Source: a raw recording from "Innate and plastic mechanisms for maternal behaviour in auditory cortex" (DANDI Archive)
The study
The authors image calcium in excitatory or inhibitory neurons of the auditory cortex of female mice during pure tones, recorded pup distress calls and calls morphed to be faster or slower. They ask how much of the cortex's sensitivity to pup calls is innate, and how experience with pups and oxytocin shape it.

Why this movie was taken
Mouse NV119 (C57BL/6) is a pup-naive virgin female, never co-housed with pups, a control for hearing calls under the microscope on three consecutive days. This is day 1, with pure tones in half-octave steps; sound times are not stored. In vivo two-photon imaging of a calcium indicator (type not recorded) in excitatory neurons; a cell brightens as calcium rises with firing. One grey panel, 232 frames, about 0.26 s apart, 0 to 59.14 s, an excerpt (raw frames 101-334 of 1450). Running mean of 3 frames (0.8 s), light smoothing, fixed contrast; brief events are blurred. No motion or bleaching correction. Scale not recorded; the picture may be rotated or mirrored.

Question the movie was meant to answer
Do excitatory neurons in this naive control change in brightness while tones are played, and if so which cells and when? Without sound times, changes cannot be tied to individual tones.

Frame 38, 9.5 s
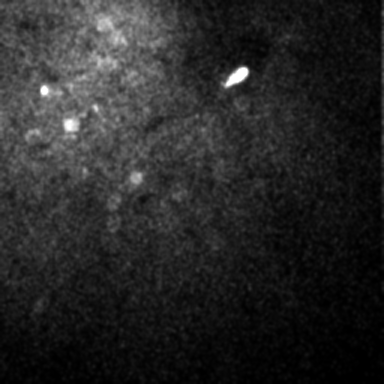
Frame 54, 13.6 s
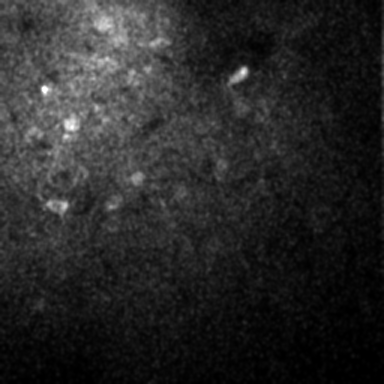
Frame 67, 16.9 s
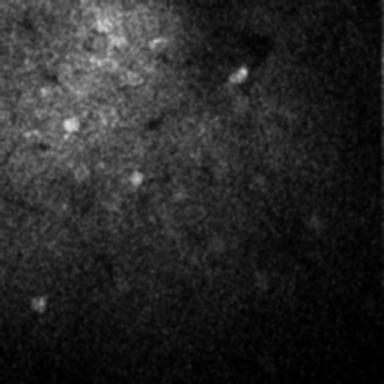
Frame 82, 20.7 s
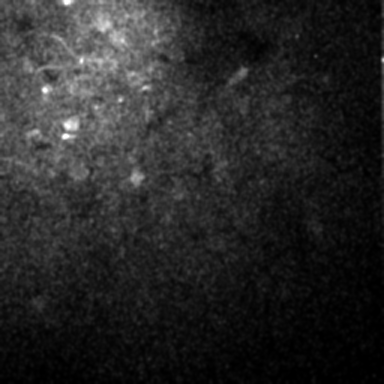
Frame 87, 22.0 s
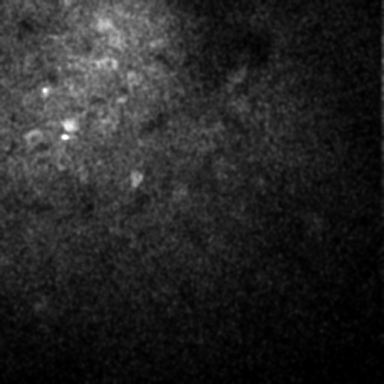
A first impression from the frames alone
One neuropil process starts its calcium events on a grid of about 5.2 s, as a repeated sound would impose. The noted onsets (about 9.7, 20.0, 30.5, 35.3, 40.7, 51.2 and 56.1 s) are spaced near 10.3, 10.5, 4.8, 5.4, 10.5 and 4.9 s. That is close to 2, 2, 1, 1, 2 and 1 steps of about 5.15 s, with misfits of roughly one frame. The unfilled slots (about 4.5, 14.9, 25.2 and 45.8 s) would be tones that do not drive this profile. By arithmetic only, 1450 raw frames at about 0.256 s is close to 72 such steps. A dendrite or axon responding to some tones and not others would look like this. Cautions: the interval was found by searching, seven events are few, and another tone recording from this mouse favoured about 6.5 s. The edge position also means part of the process lies outside the image.

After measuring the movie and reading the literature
Edge structure flashes on a likely tone grid
A small bright piece of a neuron at the edge of the picture lit up seven times, each near a multiple of about 5.1 seconds, and one neuron in a different mouse kept almost the same beat counted from the start of its own recording, so the flashes are probably ordinary responses to some of the tones, although no sound log was available to prove it.

The decisive tests, a sound log and the raw frames outside the excerpt, were not available, so the regularity is seen and its cause is inferred.

A neurite, or the clipped edge of a cell, at the top border of the field brightens repeatedly in the auditory cortex of this naive female. The reader proposed that its onsets lie on a grid of about 5.2 s. They do. All 7 large events fit a 20.11-frame step, 5 of 7 to under 0.2 frame and the rest within 0.8, and 1 of 100,000 random sets was as regular after a free period search. The first three events predict the next four to within about 0.7 frame. Two of four slots called empty hold small rises, one no larger than off-grid noise.

Other movies supply the link to sound. Of 21 active structures scanned in six movies, 2 were clearly periodic, and both gave 20.0 frames: this one and a round soma in mouse NV21. Counted from each recording's first frame, their phases differ by only 1-2 frames. With both removed, 73 of 157 events in NV21 (48 expected, p 0.022) and 24 of 48 in this movie (14 expected, p 0.052) fall on that grid; across five tone movies the combined p is 0.018, while pup calls give 14 of 57, below chance.

Several measurements weaken the wider claim. NV84 is below chance, and NV103 and the second NV119 tone movie are not significant by events. Neuropil locking, p 0.013 and 0.009 in a check, fell to 0.078 and 0.030 when the window moved half a frame, was absent in NV21, and never made 20 frames the best period. I therefore rest the case on two structures in two mice and the NV21 population.

Running-mean blur cannot make the grid: 0 of 2,000 simulated trains were as regular. Excerpting cannot either, since two excerpts with different starts agree. A 20-frame acquisition fault is unlikely because events are local, graded, absent in two slots and slow to decay, with little image shift.

I infer a tone about every 20 frames. Skipped slots fit tuning or known trial-to-trial variability, which cannot be told apart without tone identity. Neuropil brightens in the same slots as the structure (r 0.87 over 11 slots), so sound-evoked arousal remains possible.

The record gives no interval and the source paper could not be opened. The nearest opened study used tones 5 s apart and saw similar tone-evoked responses. The finding is real, probably a tone response, and biologically ordinary.

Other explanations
1. Chance regularity chosen by search (about 3%). Against: 1 in 100,000 after period search, and an independent structure in another mouse with the same period and nearly the same raw phase. For: the reader picked this structure among many.
2. Acquisition artefact every 20 frames (about 5%). For: a near-integer frame count and a phase near raw frame 0, which frame-triggered sound would also give. Against: local, graded, slowly decaying events absent at 2 of 11 slots, small image shift, and no such grid in the pup-call movie processed the same way (14 of 57). The 3-frame averaging was simulated and excluded; excerpting cannot make it because two excerpts starting at different raw frames agree.
3. Sound-evoked arousal, startle or movement rather than auditory drive to this structure (perhaps 15% as main route, within the sound-schedule explanation). For: neuropil brightens in the same slots, r 0.87. Against: no consistent image shift. Not separable here.
4. Intrinsic slow rhythm (about 4%). Against: shared period and raw phase in two mice. For: only two structures carry the point.

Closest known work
Nearest: PMC11538960 (opened): two-photon imaging of layer 2/3 mouse auditory cortex, random pure tones, 5 s interstimulus interval, ten repeats, cells responding to a subset of sounds, with the source paper's responsiveness method. Same: tone-evoked calcium responses at a comparable interval. Differs: young mice, somata, known sound times. What is left as new is only the likely timing of tones in this deposit.
PMC12685297 (opened): different ensembles respond on each repeat of a tone, so skipped slots are expected; adult A1, tones 2 s or 5.8-6.5 s apart.
PMC8387235 (opened): electrode mapping with tones at 0.5-1 Hz; different schedule.
PMC9946766 (opened): no relevant passage.

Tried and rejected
Population onset counts in the main movie peaked broadly at 33 frames with a lesser peak at 20.7, and ROI onsets at 20.1, so the crowd signal alone is ambiguous. A fixed 20.11-frame grid from raw frame 0 did worse than 20.0 in NV21 (p 0.24 against 0.009), though better in the main movie and the other NV119 movie (0.056, 0.026). The other NV119 tone movie has its strongest population period near 24.7 frames (6.3 s), close to the reader's 6.5 s, and its largest burst of rises is off the grid at phase 10-11. It was recorded in a shifted field, so the same structure could not be followed. In the pup-call movie, nearly the same field, the same patch shows no comparable large events. Neuropil as independent proof was dropped after a check.

